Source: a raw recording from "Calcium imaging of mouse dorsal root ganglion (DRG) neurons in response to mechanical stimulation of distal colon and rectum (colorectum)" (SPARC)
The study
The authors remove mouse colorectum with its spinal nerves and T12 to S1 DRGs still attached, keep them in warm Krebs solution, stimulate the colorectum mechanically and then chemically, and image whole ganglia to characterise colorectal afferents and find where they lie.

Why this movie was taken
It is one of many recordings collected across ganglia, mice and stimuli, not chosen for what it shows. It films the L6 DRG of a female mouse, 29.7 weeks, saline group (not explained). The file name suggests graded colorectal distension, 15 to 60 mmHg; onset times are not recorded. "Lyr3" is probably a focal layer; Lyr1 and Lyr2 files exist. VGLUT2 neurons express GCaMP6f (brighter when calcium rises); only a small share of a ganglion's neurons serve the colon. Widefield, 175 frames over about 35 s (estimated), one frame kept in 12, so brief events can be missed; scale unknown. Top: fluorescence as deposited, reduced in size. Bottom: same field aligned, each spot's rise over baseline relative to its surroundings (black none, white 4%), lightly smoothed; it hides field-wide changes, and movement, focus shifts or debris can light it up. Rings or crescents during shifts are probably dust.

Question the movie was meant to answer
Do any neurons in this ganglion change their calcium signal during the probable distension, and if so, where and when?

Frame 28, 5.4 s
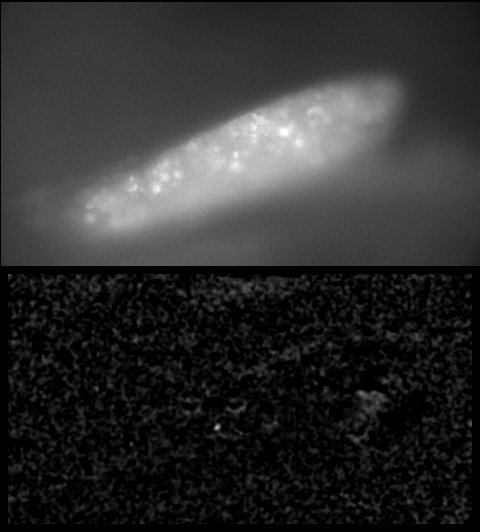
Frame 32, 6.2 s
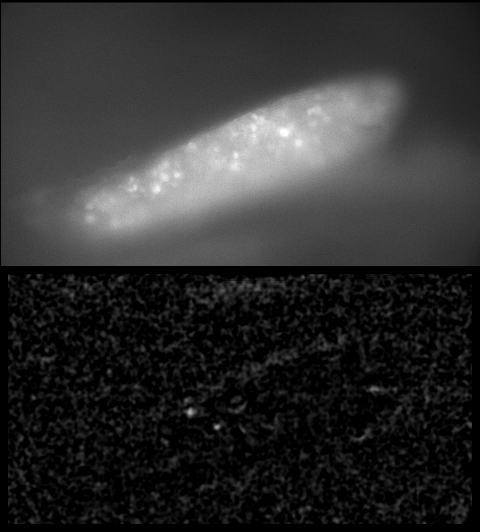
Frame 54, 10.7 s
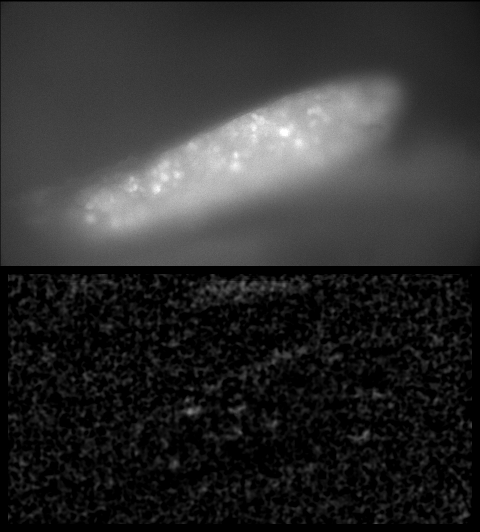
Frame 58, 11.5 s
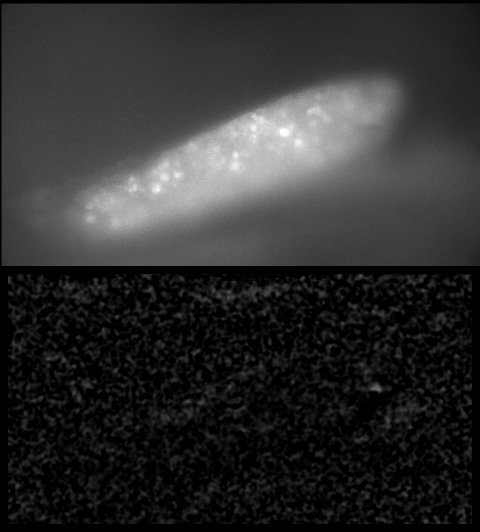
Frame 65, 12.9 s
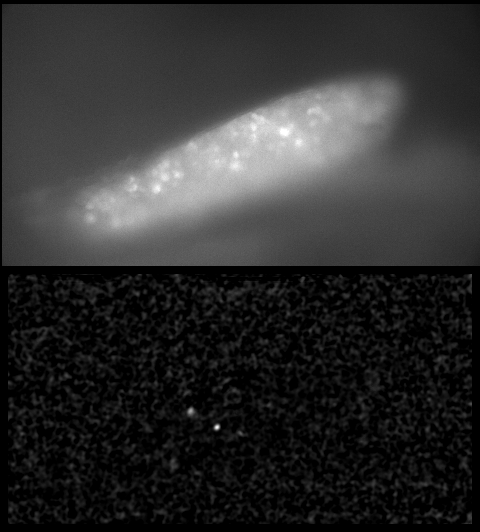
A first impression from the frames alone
One neuron answers all four held shifts, changing from short bursts to a long plateau at the last. Seen: this soma brightens 0.4 to 0.8 s after each whole-ganglion shift (about 4.8, 11.3, 17.9 and 24.3 s), always at the same place. The first three episodes are interrupted or brief and peak near 4%. The fourth is held for several seconds at up to about 7%. It usually fades while the tissue is still held. Known: low-threshold colorectal afferents respond from low pressure and adapt. Inference: this is a low-threshold, pressure-coding afferent. The shift is both the only clock and a possible stimulus, so traction on the nerve or on a mechanosensitive soma could drive the firing instead of gut stretch. Better focus at the largest shift could enlarge the last response.

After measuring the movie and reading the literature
Neuron fires during gut stretch, unpredictably in size
One small sensory nerve cell brightens during all four probable gut-stretching steps in one recording, most strongly at the last, but in a second recording what is probably the same cell responds clearly to only three steps and barely to the last, so its brightness does not track how hard the gut was stretched.

One small mid-ganglion soma brightens during each of four held displacements. Re-measured from the fluorescence panel, its means are 1.8, 2.3, 2.4 and 5.9%, with peaks of 4.2, 4.8, 5.2 and 8.8% over noise of 0.5%. The fourth response fills nearly the whole hold, the others half to two thirds. So the reader's description stands for this movie, with corrections: early fading is clear in two of four holds, the third rises, latency is in the stated range in two of four, and weak activity also occurs before the first shift and after the third release. The third hold is the weakest: a few of 499 other positions match its contrast.

Movement, focus or processing do not explain the whole. The footprint is round and fixed, simulated motion and blur give at most 1.3%, neighbours' mean contrast is flat, the fourth hold is about 12 null SD, and odd and even frames agree. This is neuronal calcium.

The proposed meaning is weaker. Tests that would settle it cannot be run: there is no logged pressure, no nerve pull without distension, and no repeat at one focus. What can be run goes against pressure coding. The same ganglion was filmed at another focus, Lyr2, with nearly the same shift timing. A responder sits 0.2-0.4 pixel from the mapped site, so it is probably the same neuron. It responds clearly in three of four holds: a plateau in the first, late in the second, a plateau in the third. In the fourth, at the largest displacement, 2.8% of 464 other positions do as well. Lyr2 defocus contributes, as the footprint widens, but integrated signal falls from 630 to 116. Thus activity is clear in seven of eight holds, and locking is joint p 0.0006, while the escalation appears in one of two movies. Neither pressure coding nor proportional traction fits both.

The best reading is a low-threshold-type, distension-activated afferent with irregular firing. Seen: hold-locked calcium in one soma, two movies. Untested: gut origin, cause of the bursts, identity across runs. Irregular traction responses and two stacked neurons remain possible. Contraction is an idea with one burst for it and one movement against it.

Nearest known is PMC6513768, with PMC7991386: cells responding to all four 5-second steps are a defined class, and both caution against reading transient size. I found no comparison of one soma across runs, but searches covered titles and abstracts only. What is left as new is a modest, unproven hint from one cell.

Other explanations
1. Motion or focus artefact. For: events follow whole-ganglion shifts; hold 3 of Lyr3 and hold 4 of Lyr2 alone lie within the range of other positions. Against: fixed round footprint, neighbours flat on average, simulations at most 1.3%, activity stops in mid-hold. About 3%.
2. Traction on nerve or soma drives firing. For: shift is the only clock. Against proportional traction: Lyr2's largest displacement gives the smallest response; Lyr3 activity ends mid-hold while displacement stays. Irregular or adapting traction responses are not excluded. About 15-20%.
3. Pressure-coding low-threshold afferent, with Lyr2 defocused in hold 4. For: Lyr2 footprint widens from sigma 2.2 to 3.0 px, and neighbour contrast varies widely (SD 16.8%). Against: integrated signal still falls from 630 to 116; neighbours -2.7% on average. About 15%.
4. Two stacked neurons in Lyr2 and Lyr3. For: planes may be tens of micrometres apart (PMC6513768 used 50); traces correlate at only 0.22. Against: sites agree to 0.4 px; the upper responder also matches. About 15%. If true, the run-to-run comparison fails.
5. Gut contractions set the bursts. For: Lyr2's 15.5 s burst follows an upward drift at about 14.7 s; muscular afferents respond to contraction. Against: Lyr3's mid-hold movement at 8.2 s comes as the signal fades. One case each way; untested, and compatible with the main explanation.
6. Spontaneous firing only. For: small events before and between holds. Against: joint p 0.0006. About 5%.

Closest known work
Nearest: PMC6513768 (opened): same laboratory and preparation; 791 afferents; low-threshold muscular cells respond to all four 5-s steps; Fig. 3B caption indicates distension traces; notes that transient size varies between neurons and prefers counting transients. Same: response to every step. Left as new: only the unproven reordering of one soma's responses between two runs.
PMC7991386 (opened): same classes, plus the caveat that transient size is not quantitative.
PMC6288476 (passages): muscular afferents respond to stretch from low thresholds and to contraction; a review, no somatic imaging run.
PMC3791392 (passages): stretch-activated calcium signals in colonic endings with muscle paralysed; endings, not somata.

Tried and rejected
- Motion rebuilt from border steps plus sub-pixel residual: approximate only (total variation did not fall), good to about half a pixel.
- Sharpness as focus clock: whole-ganglion sharpness rises about 3% in holds 2 and 4; too small, and the upper cell is flat in hold 4.
- Lyr1 responder at (200,174) as the same soma: about 9 px from the mapped site.
- T13 20200930 and S1 20200826: slow drift or motion-locked contrast, no clean repeat; the hold windows printed for the three other ganglia come from this mouse and do not apply.
- Searches on variability and contraction-driven bursts found nothing closer.
- Processing: the bottom panel is smoothed and clips at 4%, so it hides the true hold-4 size; I used the top panel. Frames kept are 1 in 12 of 2,100 (about 5 per s), so single spikes can alias, but hold means are stable in odd and even frames. Widefield summing of depths could merge stacked cells.

